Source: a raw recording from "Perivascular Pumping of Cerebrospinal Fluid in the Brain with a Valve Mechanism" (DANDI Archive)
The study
The authors used two-photon microscopy in living mice to image penetrating branches of the middle cerebral artery at two depths (0 and 100 µm), with whisker air puffs to study functional hyperemia, the blood-flow response to neural activity. The study asks how arterial wall motion could pump cerebrospinal fluid along the spaces around these vessels.

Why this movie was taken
It is one of many similar recordings, not chosen for what it shows, so it may be uneventful. Male C57BL/6JRj mouse 309, 104 days old, recording 6, depth 100 µm (from the session name; the stock description says 0 µm). One grayscale panel shows FITC dye in the blood: vessel lumens are bright, so their width reports diameter; the wall and the fluid space are not labelled. The round profile near the centre is the penetrating artery in cross-section; other vessels lie around it. Baseline 0 to 30 s, air puffs 30 to 60 s (protocol timing), no stimulus 60 to 91 s. There are 180 frames, each averaging 30 raw frames (0.5 s), so heartbeat pulsation is not resolved. Contrast is fixed; motion and bleaching are uncorrected. Comb-like edges would be a scan artefact. Scale is not recorded; the picture may be rotated or mirrored.

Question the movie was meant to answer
Does the artery's lumen diameter change at this depth across baseline, whisker stimulation and the period afterwards, and if so, when and how?

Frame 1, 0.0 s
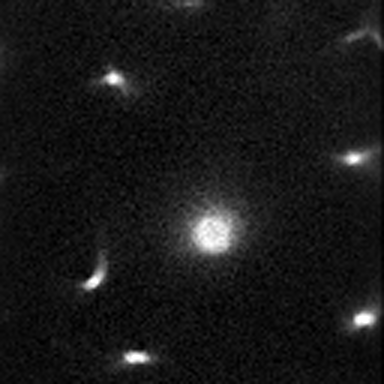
The penetrating artery carries blood from the brain surface down into the cortex, and here it is cut across about 100 µm deep. FITC in the plasma fills its lumen as a nearly round, sharply bounded disc. Red cells exclude the dye, but their passage is blurred out by the half-second averaging. Around the lumen, unseen, lie endothelium, a ring of contractile smooth muscle, and the perivascular space bounded by astrocyte endfeet. The smaller, brighter spots and short curved segments are probably capillaries crossing the focal plane. None lies close to the artery, which fits the capillary-free sleeve known around oxygen-rich cortical arterioles. The faint halo, stronger on one side, is probably out-of-focus dye from a slightly tilted vessel, so it should not be read as wall or leakage.

At rest, smooth muscle tone holds such arteries partly constricted, often with slow vasomotion. In other work, whisker-driven neural activity relaxes this muscle within seconds through signals from neurons, astrocytes and endothelium, and the widening lumen could displace fluid in the surrounding space. The puffs from 30 s test whether that happens here.

The artery is now in unstimulated baseline. One frame gives a reference diameter, but cannot show how much tone the muscle holds or whether the lumen is steady.

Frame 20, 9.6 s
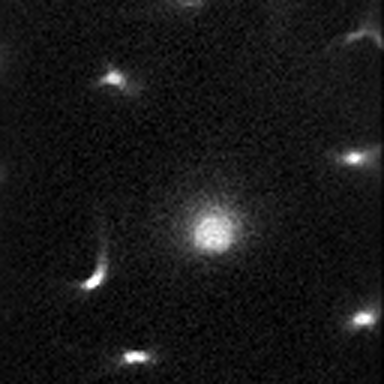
The artery widens briefly at the start of baseline and then slowly regains tone. Its lumen gains about 6 to 7% between 0 and 1.5 s, holds for roughly two seconds, and by 9.6 s is about 9% narrower than at that early peak. The smooth muscle ring is therefore not holding a fixed balance with blood pressure even at rest: it lets go quickly, then tightens over several seconds. No stimulus has been given, so this is spontaneous, possibly slow vasomotion or a bout of whisking or fidgeting, which dilates cortical arteries in other work (PMC8802326) but was not recorded here. One rise and fall cannot show a rhythm.

The plasma dye in the artery dims by several percent as the lumen narrows, while the curved capillary keeps its overall signal and shows slightly more of its tail. A small depth shift may contribute, but does not readily explain a change on all sides of the lumen. As the wall draws inward, the surrounding space should be taking fluid back, slowly and in small amounts.

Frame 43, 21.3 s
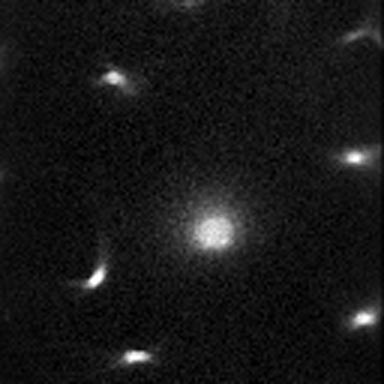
The artery keeps slowly tightening through the second third of baseline. Its lumen remains nearly round but loses about another 4% between 9.6 and 21.3 s, interrupted by a faint, brief fullness near 15 s, and now stands about 12% below its early peak. The smooth muscle is probably still rebuilding tone after the opening dilation. The record now spans about two cycles of a 0.1 Hz rhythm without a regular repeat, so what it shows is one slow relaxation and recovery, not clear vasomotion. Wall movement this slow and small would draw only a little perivascular fluid back.

The curved capillary shows a shorter tail, with its brightest stretch slightly further along the bend, and the branched capillary also changes outline. Such flickering in separate vessels could reflect slight tissue movement or the varying mix of red cells and plasma passing through. It comes and goes, whereas the artery's narrowing is a steady trend.

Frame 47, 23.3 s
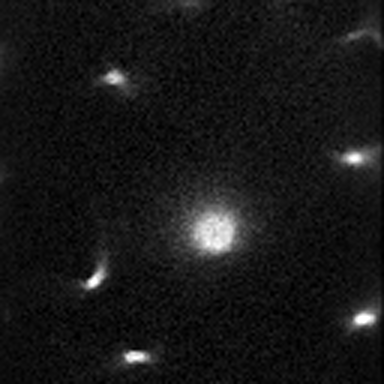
The artery makes a quick spontaneous dilation. After about 21.8 s its lumen widens by roughly 10% in a second and a half, reaching that size by 23.3 s, and the edge moves outward on all sides. This is about ten times the frame-to-frame scatter of the measured width.

The puffs are not due until 30 s, so this is not a response to them. The smooth muscle has let go of some tone on its own. In other work, whisking and small body movements drive dilations of this kind (PMC8802326), and slow vasomotion is the other candidate; neither behaviour nor neural activity was recorded here. The wall should be pushing outward on the perivascular fluid.

The steep edge of the lumen, on the side away from the halo, moves outward without becoming more blurred, so a depth shift alone is an unlikely cause. Any later response to the puffs will have to be judged against a resting artery that can widen by a tenth unprompted.

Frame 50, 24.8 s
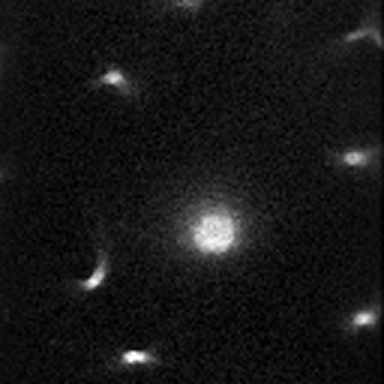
The artery has reached the top of its spontaneous dilation and is just starting to tighten. Its lumen peaks at 23.3 to 23.8 s and has given back about 2% by 24.8 s, so the loss of muscle tone was brief.

The sharper change is in two capillaries lying on the same side of the artery. Both lose about a quarter to a third of their plasma signal together within the last half-second, while the artery, the curved capillary and the other bright one at the far end keep theirs. Neither the two vessels nor their neighbours jump sideways. One possibility is that red cells have entered a branch that feeds both, displacing dyed plasma; that would be a change in how blood cells divide among capillaries, shortly after the artery dilated. The other is a local tilt or depth shift confined to that side. Individual cells are not resolved, so I cannot choose. The branched capillary fades at 24.3 s and brightens again, a flicker that does not match this step.

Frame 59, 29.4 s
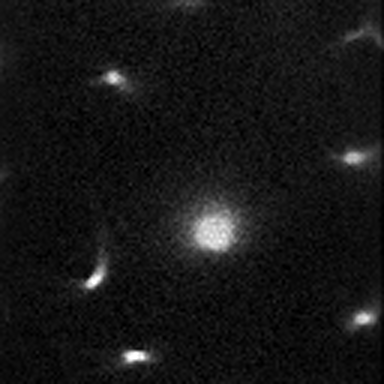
The artery finishes its spontaneous dilation and returns to its earlier calibre just before stimulation. Its lumen narrows steadily by about 4 to 5% between 24.8 and 29.4 s, so the smooth muscle has taken several seconds to undo what it released in a second and a half. That quick opening and slow closing also fits the widening at the start of the recording.

The two capillaries that dimmed at 24.8 s stay dim, so that was a lasting step and not the passage of a single cell. The rest of the vessels hold their positions, and the branched capillary flickers. A lasting change in red-cell filling of that branch or a small permanent tilt of the tissue would each fit.

The artery thus enters stimulation at rest, but its baseline has already ranged over about 13% in width. A convincing response to the puffs would have to exceed 10% and be tied to their onset.

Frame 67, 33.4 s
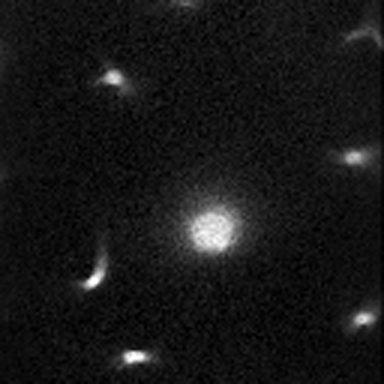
The artery is probably beginning its functional dilation. Its lumen stays at resting calibre through the first two seconds of the puffs, then widens from about 32.4 to 33.4 s, ending about a tenth broader than at 29.4 s and still rising. The plasma signal brightens as the disc fills out. The edge moves outward on most sides, furthest toward the curved capillary and on the haloed side, where the boundary is shallowest and a small change looks largest.

A lag of two to three seconds suits neurovascular coupling known from other work: active neurons, with astrocytes and endothelium, signal the smooth muscle to lower its calcium, and blood pressure then stretches the slackening wall. In awake mice, smooth-muscle calcium falls to its first low about 2.5 s after whisker puffs start (PMC9780254). None of these signals is labelled here. The outward wall movement would squeeze the perivascular space and push some fluid along it.

The timing fits the puffs, but the size so far only matches the unprompted dilation at 23.3 s. It must grow further to stand apart.

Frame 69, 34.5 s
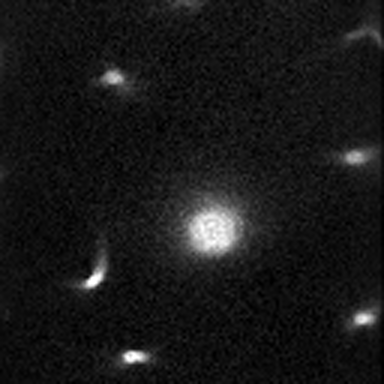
The artery is still dilating, and the response now clearly exceeds anything in baseline. Its lumen widens through 34.0 s and by 34.5 s is about 20% wider than at the end of baseline, twice the gain of the spontaneous dilation at 23.3 s. The edge moves outward around the whole circumference, as expected if the muscle ring is relaxing throughout and blood pressure is stretching it.

The steep side of the lumen moves outward with little extra blur and the surrounding capillaries keep their positions, so a depth shift is an unlikely explanation. The capillaries do not widen comparably, which suggests that the calibre change lies mainly in the muscular artery.

Because resistance to flow falls steeply with radius, this much widening could roughly halve it locally, delivering more blood to active cortex, though flow is not measured here. The lumen's cross-section has grown by more than two fifths, so the advancing wall is probably pushing perivascular fluid along or out of its space. No plateau is visible yet.

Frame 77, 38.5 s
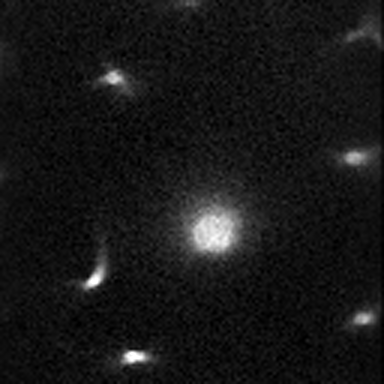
The artery's dilation has peaked early and is partly reversing, although by the protocol the puffs are still running. Its lumen reaches its greatest width at about 35.5 s, roughly 24% above its size just before the response, and then narrows steadily through 38.5 s, losing a little under half of the gain.

The smooth muscle is regaining tone, and more slowly than it let go: opening took about three seconds, and the lumen needs about that long to give back half. In awake mice, an early peak within the first 5 s of whisker puffs is usual, but there the diameter then climbs further if the puffs continue (PMC9780254), so a fall at this point is a departure. Neural adaptation, delayed inhibition or a burst of arousal at puff onset could produce it; none is measured. As the wall draws inward, the perivascular space should widen again and could take fluid back.

One capillary dips in brightness for about half a second at 38.5 s while the others hold, probably a passing blood cell or a flicker, so it says little about the artery.

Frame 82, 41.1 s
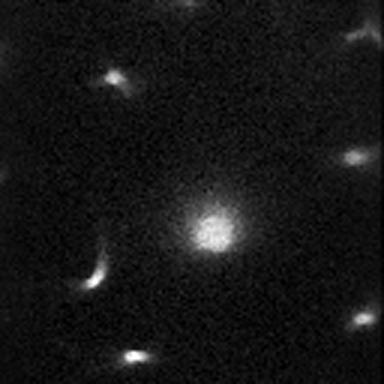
The artery is still giving back its dilation at the same pace, although by the protocol the puffs have almost 20 s left. Its lumen narrows smoothly by about 7 to 8% between 38.5 and 41.1 s, but it is still about 5% wider than just before the response, so the recovery is not complete.

The smooth muscle has rebuilt most of its tone with no sign of levelling off, so the response so far looks like a transient peak with no plateau. Adapting neurons are one explanation; another is that the peak partly reflected arousal at puff onset, which was not recorded. The inward wall movement should let the perivascular space go on refilling.

The artery's out-of-focus halo weakens along with the lumen, as it would if the whole vessel were narrowing through a range of depths, and the capillaries stay in place. A depth shift is therefore not needed to explain the narrowing.

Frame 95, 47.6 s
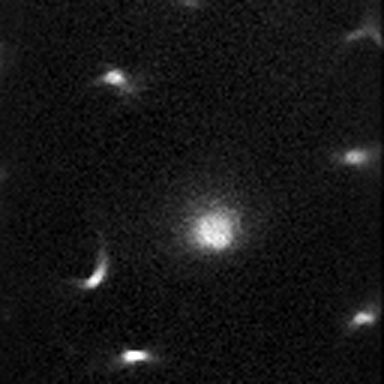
The artery goes on tightening and passes below its pre-stimulus calibre while, by the protocol, the puffs continue. Its lumen loses another 7 to 8% between 41.1 and 47.6 s, crosses its pre-puff width at about 43 to 44 s, and ends about 3% below it.

The smooth muscle now holds slightly more tone than before the puffs began. The response has therefore gone from a strong early dilation to a mild undershoot under a nominally unchanged stimulus, with no raised plateau. Adapted neural drive alone would bring the lumen back to rest; going below it suggests some active constriction, a slow drift toward more tone, or a small change in the plane of section. The wall is still moving inward, but slowly, so perivascular fluid should be returning only gently.

The capillaries keep their positions apart from a slight common drift, and the curved one's tail fades and sharpens without a lasting change.

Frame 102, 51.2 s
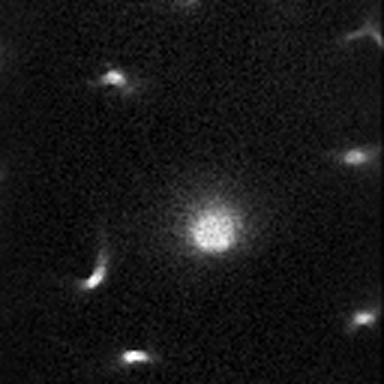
The artery starts a second dilation about 20 s into the puffs. Its lumen first sinks to its narrowest so far at about 50.2 s, then widens by about 15% in the single second to 51.2 s. The disc is fuller and the edge advances on all sides, much too fast and too far for scatter.

The smooth muscle is losing tone again, and the wall is once more pressing on the perivascular fluid. A late second phase is known under sustained whisker puffs: in awake mice, smooth-muscle calcium dips at about 2.5 s and again between 20 and 30 s, and the late phase depends partly on astrocyte calcium (PMC9780254). The timing here is similar, though in that work the artery stayed wide between the two, whereas this one had fully tightened. Renewed whisking or arousal, or slow vasomotion, could also do this, and none was recorded.

The capillaries stay in place, so a depth shift is an unlikely cause of so abrupt a change.

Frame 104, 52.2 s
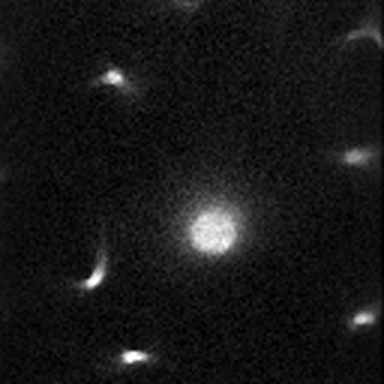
The artery is still widening, so the second dilation is now as convincing as the first. Its lumen grows by another 7% or so by 52.2 s, bringing the total gain to about 23% over 47.6 s, close to the 24% of the first peak. It starts from a slightly narrower lumen, so the absolute width is still a little below that first peak. The edge moves out almost equally on all sides, which fits relaxation around the whole muscle ring, with blood pressure stretching the wall outward against the perivascular fluid. This time the opening has been faster, taking under two seconds.

A renewed relaxation of full size about 21 s into the puffs shows that the artery can still dilate strongly after its early response has faded. This recording cannot separate a late phase of neurovascular coupling from renewed arousal or slow vasomotion.

The capillaries stay in place without widening comparably, although one dims and the branched one changes outline. A depth shift does not explain the round, persistent expansion.

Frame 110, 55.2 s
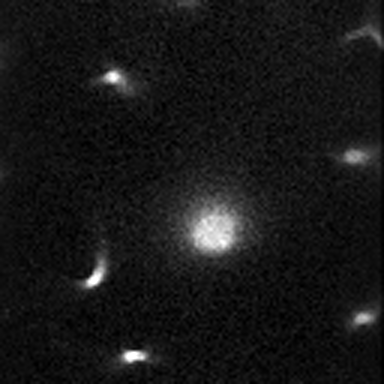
The artery's second dilation has peaked and is reversing, although by the protocol the puffs still have about 5 s left. Its lumen reaches its greatest width at about 52.7 s, some 27% above its 50.2 s minimum, then narrows steadily and by 55.2 s has given back about a third of the gain. The smooth muscle is regaining tone on all sides, again more slowly than it let go, and the perivascular space could be refilling.

Two rises and falls under nominally unchanged puffs show that the artery is not simply following the stimulus. The peaks lie about 17 s apart. Each is more than twice the size of the spontaneous dilation at 23.3 s, which argues that the puffs, or behaviour they provoked, amplified them. A two-phase response to sustained puffs would fit, as would separate bouts of whisking or arousal, or slow vasomotion enlarged by the stimulus. Two peaks cannot establish a rhythm.

The capillaries keep their positions, so the narrowing is unlikely to be a shift in depth.

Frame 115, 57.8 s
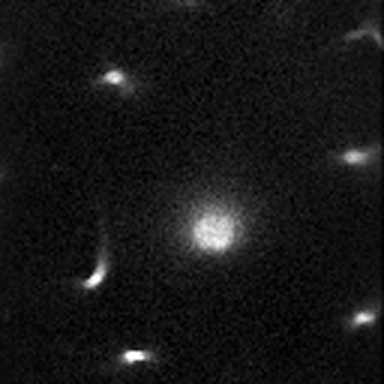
The artery is still regaining tone about 2 s before the puffs are due to end. Its lumen narrows steadily by about 5% between 55.2 and 57.8 s. It is then still about 10% wider than just before the second dilation and some 5 to 7% wider than before the puffs began, so it has not yet recovered fully.

Because the smooth muscle was already tightening before the stimulus stopped, the end of the puffs did not trigger this reversal. Fading neural drive or arousal, or the falling phase of slow vasomotion, would each fit. The slow closing resembles the recovery from the first dilation. The inward wall movement should let perivascular fluid return, but only gently.

The curved capillary's tail lengthens and fades, and the two capillaries that dimmed in baseline brighten slightly without returning to their earlier level. Neither change matches the artery's steady course.

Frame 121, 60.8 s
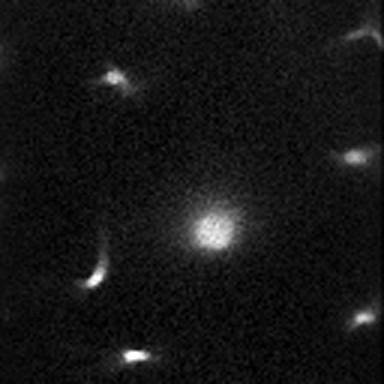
The artery keeps tightening across the end of the puffs, at 60 s by the protocol, and only now reaches its pre-stimulus calibre. Its lumen loses about 8% between 57.8 and 60.8 s, at much the same pace as before, and ends within about 2% of its width just before the puffs. The smooth muscle is completing its recovery from the second dilation, and the perivascular space should be regaining the last of its displaced fluid.

The narrowing runs smoothly through 60 s without a kink, so it belongs to the recovery that began near 53 s and not to the end of the stimulus. Less than a second has passed since the puffs were due to stop, shorter than the two to three seconds the artery took to respond to their start, so nothing can yet be said about a response to their end.

The capillaries keep their positions, apart from small flickers in brightness.

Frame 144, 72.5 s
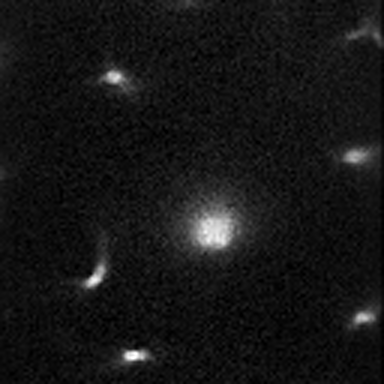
The artery settles slightly below its pre-stimulus calibre in the first 12 s after the puffs. Its lumen bottoms out at about 61.3 s, recovers by some 4% near 64 s, then drifts down again and is narrowest at about 70.5 s. By 72.5 s it is 4% or so below its pre-puff width. The smooth muscle may be holding a little extra tone, with one faint, brief relaxation 3 to 4 s after the puffs ended. The slow decline could also come partly from tissue drift, since all the vessels move slightly together.

If the two earlier dilations belonged to a regular rhythm, a third peak would be due near 70 s, and the lumen is at a low point instead. This weakens steady vasomotion as their cause and favours something tied to the puff period, such as late-phase neurovascular coupling, whisking or arousal. Irregular vasomotion remains possible.

At 71.5 to 72.0 s the curved capillary loses much of its plasma signal on either side of one bright bead, then refills by 72.5 s. Blood cells, perhaps a slow white cell or a cluster of red cells, probably displaced the plasma for about a second. The artery and the other capillaries do not change with it.

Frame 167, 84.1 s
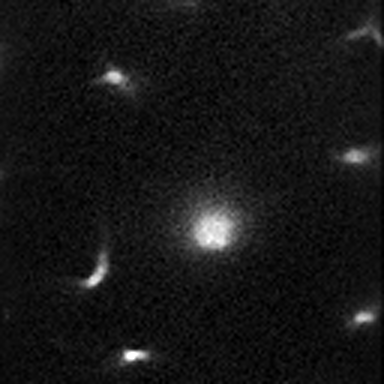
The artery stays slightly below its pre-stimulus calibre until about 80 s, then relaxes a little. Its lumen is nearly constant and narrow through 80.1 s, widens by some 4 to 5% in about a second, and holds that through 84.1 s. The smooth muscle has therefore probably given up a small amount of tone, far less than during the puffs. A small depth shift could contribute. There is no third dilation of the earlier size, and the long quiet stretch still favours a link between the two large dilations and the puff period, although one trial cannot prove it.

The curved capillary is interrupted twice more, at 75.0 and 83.6 s. Each time its outer limb loses plasma dye for one half-second frame while the bend stays bright, and it refills in the next. Its neighbours and the artery are undisturbed, so a tissue shift is unlikely. Blood cells probably fill the narrow lumen as they pass and briefly displace the plasma. They pass without lasting blockage, and nothing shows that they are related to the artery's tone.

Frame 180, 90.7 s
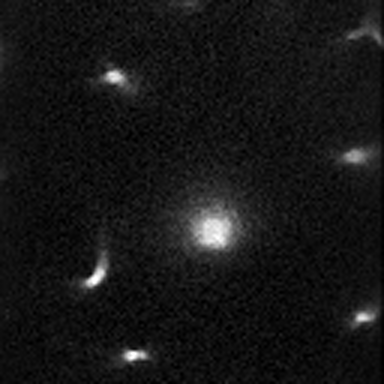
The artery gives back its small late relaxation and ends the recording slightly narrower than before the puffs. Its lumen keeps the 84.1 s width to about 87.7 s, then narrows by 4 to 5% by 90.7 s, so the smooth muscle shows no sustained loss of tone. At 87.7 s the curved capillary again loses plasma dye around one bright spot for half a second and then refills, which suggests another passing blood cell or cluster.

Over the whole trial, the lumen made small unprompted dilations in baseline (about 6 to 7% at the start and 10% near 23 s), then widened by about 24% to a peak at 35.5 s and by about 27%, from a narrower start, to a peak at 52.7 s. Each opened in about one and a half to three seconds and closed over several, and the second recovery was completed only around the end of the puffs. The following 30 s brought changes of 4 to 5% around a calibre a few percent below the pre-puff level. This fits a two-phase functional response on top of a restless baseline, so slow pushing on perivascular fluid was probably largest during stimulation. Unrecorded whisking or arousal could still explain some of it.

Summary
Smooth muscle around the penetrating artery sets its calibre by balancing contractile tone against blood pressure. Whisker-driven neural activity is known from other work to relax this muscle, and the widening wall could displace fluid in the surrounding space. Here the artery was restless even in baseline: it was about 6 to 7% wider at 1.5 s than at the start, slowly tightened, and dilated by about 10% within 1.5 s near 23 s, then recovered by 30 s. After the puffs began at 30 s, its lumen widened from about 32.4 s to a peak at 35.5 s, about 24% above its size just before. It then tightened steadily, passed its pre-puff width at about 43 to 44 s and was narrowest at 50.2 s. A second dilation opened in under two seconds and peaked at 52.7 s, about 27% above that minimum. It closed slowly and reached pre-puff calibre only at about 60.8 s, as the puffs ended. Afterwards the lumen stayed a few percent below its pre-puff width, with small widenings of 4 to 5% near 64 s and from about 80 to 88 s. The muscle therefore probably relaxed strongly twice during stimulation and regained tone each time. Neither muscle activity nor perivascular fluid was labelled, so pumping is inferred.

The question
Yes, the artery's lumen changes at this depth. It dilates by about 24% with a lag of two to three seconds after the puffs begin (29.4 s against 33.4, 34.5 and 35.5 s), recovers while they continue, and dilates by a similar amount again from 50.2 to 52.7 s. Recovery from the second runs through the end of the puffs, and the next 30 s show only small changes. The first dilation fits functional hyperemia. The second fits a late phase known under 30 s of whisker puffs in awake mice, where smooth-muscle calcium dips at about 2.5 s and again at 20 to 30 s (PMC9780254), though there the artery did not tighten fully in between. Another recording of the same mouse at this depth shows two dilations during the puffs, peaking at 35.5 and about 52 s, and the four other recordings examined also show an early and a later peak, with the later one between 41 and 54 s. This makes chance an unlikely explanation for both. Baseline dilations of up to a tenth, and a 13% one after the puffs in the same mouse's other recording, show that the artery also dilates unprompted. The widths vary by only about 1% from frame to frame, but slight tissue drift was uncorrected, so the slow decline in resting calibre is uncertain. Without whisking or arousal records, the movie cannot tell whether the puffs act through sensory activity or through behaviour they provoke.

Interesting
1. The artery dilated twice, about 17 s apart, during nominally steady puffs, and tightened below its pre-puff calibre in between. A late astrocyte-dependent phase, adapting then renewed neural drive, or bouts of whisking could explain this. I am confident of both dilations, and fairly confident that they are linked to the puffs because other recordings repeat the pattern, but not of the mechanism. Whisker and pupil video, neuronal and astrocyte calcium imaging and unstimulated controls would test it.

2. The artery opened faster than it closed. The large dilations rose in about 1.5 to 2.5 s and took about 4 s to give back half, and the spontaneous one near 23 s had the same shape. Quick loss of tone and slow recovery would push perivascular fluid out faster than it is taken back. My confidence in the shape is high. Whether it gives net flow is unknown: in simulations, functional hyperemia exchanged fluid with the subarachnoid space but drove little directional flow (PMC7441569). Imaging labelled perivascular fluid with the wall would test it.

3. The capillaries did not widen comparably with the artery, but their plasma signal changed on its own. Two on the same side dimmed together by a quarter to a third at 24.8 s and never recovered, and the curved one briefly lost dye at 71.5 to 72.0, 75.0, 83.6 and 87.7 s. Passing blood cells probably explain the brief losses, with moderate confidence; for the lasting step, a change in red-cell filling or a local tissue tilt are both possible. Line scans of red-cell flux and a focal stack would separate these.

